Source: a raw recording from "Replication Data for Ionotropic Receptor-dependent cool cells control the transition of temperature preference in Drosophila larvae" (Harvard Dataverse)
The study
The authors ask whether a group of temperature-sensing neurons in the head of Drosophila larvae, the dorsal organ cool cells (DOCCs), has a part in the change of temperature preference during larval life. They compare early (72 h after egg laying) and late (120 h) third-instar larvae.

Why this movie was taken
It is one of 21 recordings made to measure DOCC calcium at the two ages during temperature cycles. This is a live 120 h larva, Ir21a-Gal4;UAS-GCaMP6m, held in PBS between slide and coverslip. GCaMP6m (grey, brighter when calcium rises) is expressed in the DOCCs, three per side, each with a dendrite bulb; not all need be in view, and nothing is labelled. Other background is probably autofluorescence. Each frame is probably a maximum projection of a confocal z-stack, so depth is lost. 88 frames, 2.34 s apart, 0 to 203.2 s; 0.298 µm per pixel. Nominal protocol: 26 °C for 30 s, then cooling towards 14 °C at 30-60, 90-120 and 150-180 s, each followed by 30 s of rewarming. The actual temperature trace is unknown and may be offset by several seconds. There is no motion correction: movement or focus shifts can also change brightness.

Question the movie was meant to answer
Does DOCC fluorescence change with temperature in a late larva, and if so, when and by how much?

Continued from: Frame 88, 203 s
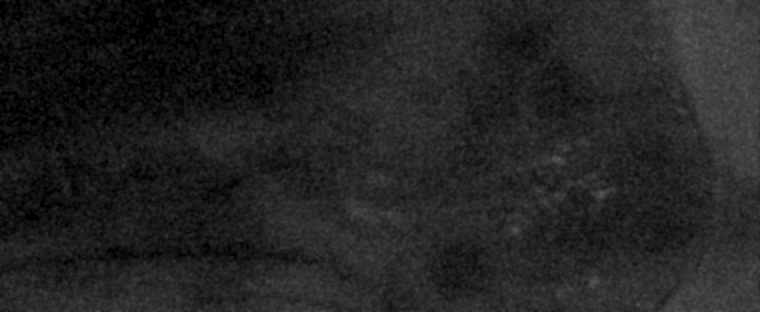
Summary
Dorsal organ cool cells signal cooling. In earlier work, Ir21a, Ir25a and Ir93a were needed for cold-evoked depolarization, which raises calcium; warming quiets the cells [PMC4851551, PMC5052030]. In this larva, two somata showed modest GCaMP6m signal at baseline (0-28 s). Both brightened from about 30 s, strongly by 33-35 s, and their dendrites and the upper bulbs followed. A third, more anterior soma became distinct by 47 s and is probably the slower B-type cool cell [PMC11459462], although head movement helped reveal it. Calcium stayed high past nominal rewarming, then fell in all three cells from about 70-75 s, leaving faint smears below the starting baseline by 91 s. Second and third responses began near 98 s and 161-163 s, and their shared falls near 128-133 s and 187-192 s. By 203 s the somata were almost lost again. Cold-driven channel opening, then closure with calcium extrusion, would explain these reversible cycles; slow reporter decay probably stretched each fall. The head also moved, mostly in the first cycle, so depth changes altered which cells and bulbs were visible.

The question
Yes for timing, only roughly for size. DOCC fluorescence clearly rises and falls three times in this 120 h larva, in step with the nominal cycle but late. The rises at 30-35, 96-100 and 161-168 s, and the falls at 70-79, 126-133 and 187-203 s, show it best. From 96 to 98 s and from 161 to 163 s, the somata barely moved and the strands ahead did not brighten, so calcium is the best explanation. The upper soma, which was never clipped, peaked at roughly 3.9, 2.9 and 2.6 times its starting height above the tissue. These are estimates, because depth changes and the display scaling affect them, and the third cell was clipped. Without the temperature trace, true delays and thresholds stay unknown. One larva cannot show any age difference.

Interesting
1. Onsets came later each cycle (about 0, 8 and 12 s after nominal cooling), while falls stayed roughly 60 s apart, so responses shortened. Two other 120 h larvae reached half-height at almost the same times (about 31, 97 and 164 s) and shortened too. The shared temperature cycle is therefore the likely cause, with moderate to high confidence, rather than adaptation in this animal. The decline in peak height could still include adaptation. Recording temperature beside the larva would test both.

2. The third cell rose late in every cycle but fell with the others. It is the most anterior soma, as expected of the B-type cell, which in other work is activated at a lower temperature and more slowly than its two A-type neighbours [PMC11459462]. Confidence is moderate. Movement helped reveal it in the first two cycles, but from 180 to 185 s it doubled while the neighbours, the head tip and the cell positions stayed steady. A ratiometric reporter with a red reference and slow temperature ramps could settle it.

3. The somata dropped well below their starting brightness after each rewarming, at positions where they had been visible before, and two other 120 h larvae did the same. Warming may silence a resting activity present at 26 °C. Confidence is moderate, because a heat-driven focus shift could recur in every recording. The head itself moved rearward by about 23 µm in the first cycle, 6 µm in the second and under 2 µm in the third, while calcium still rose strongly, so the movement looks more like settling or thermal drift than a cool-cell reflex. Beads and Ir21a mutants would be useful controls.

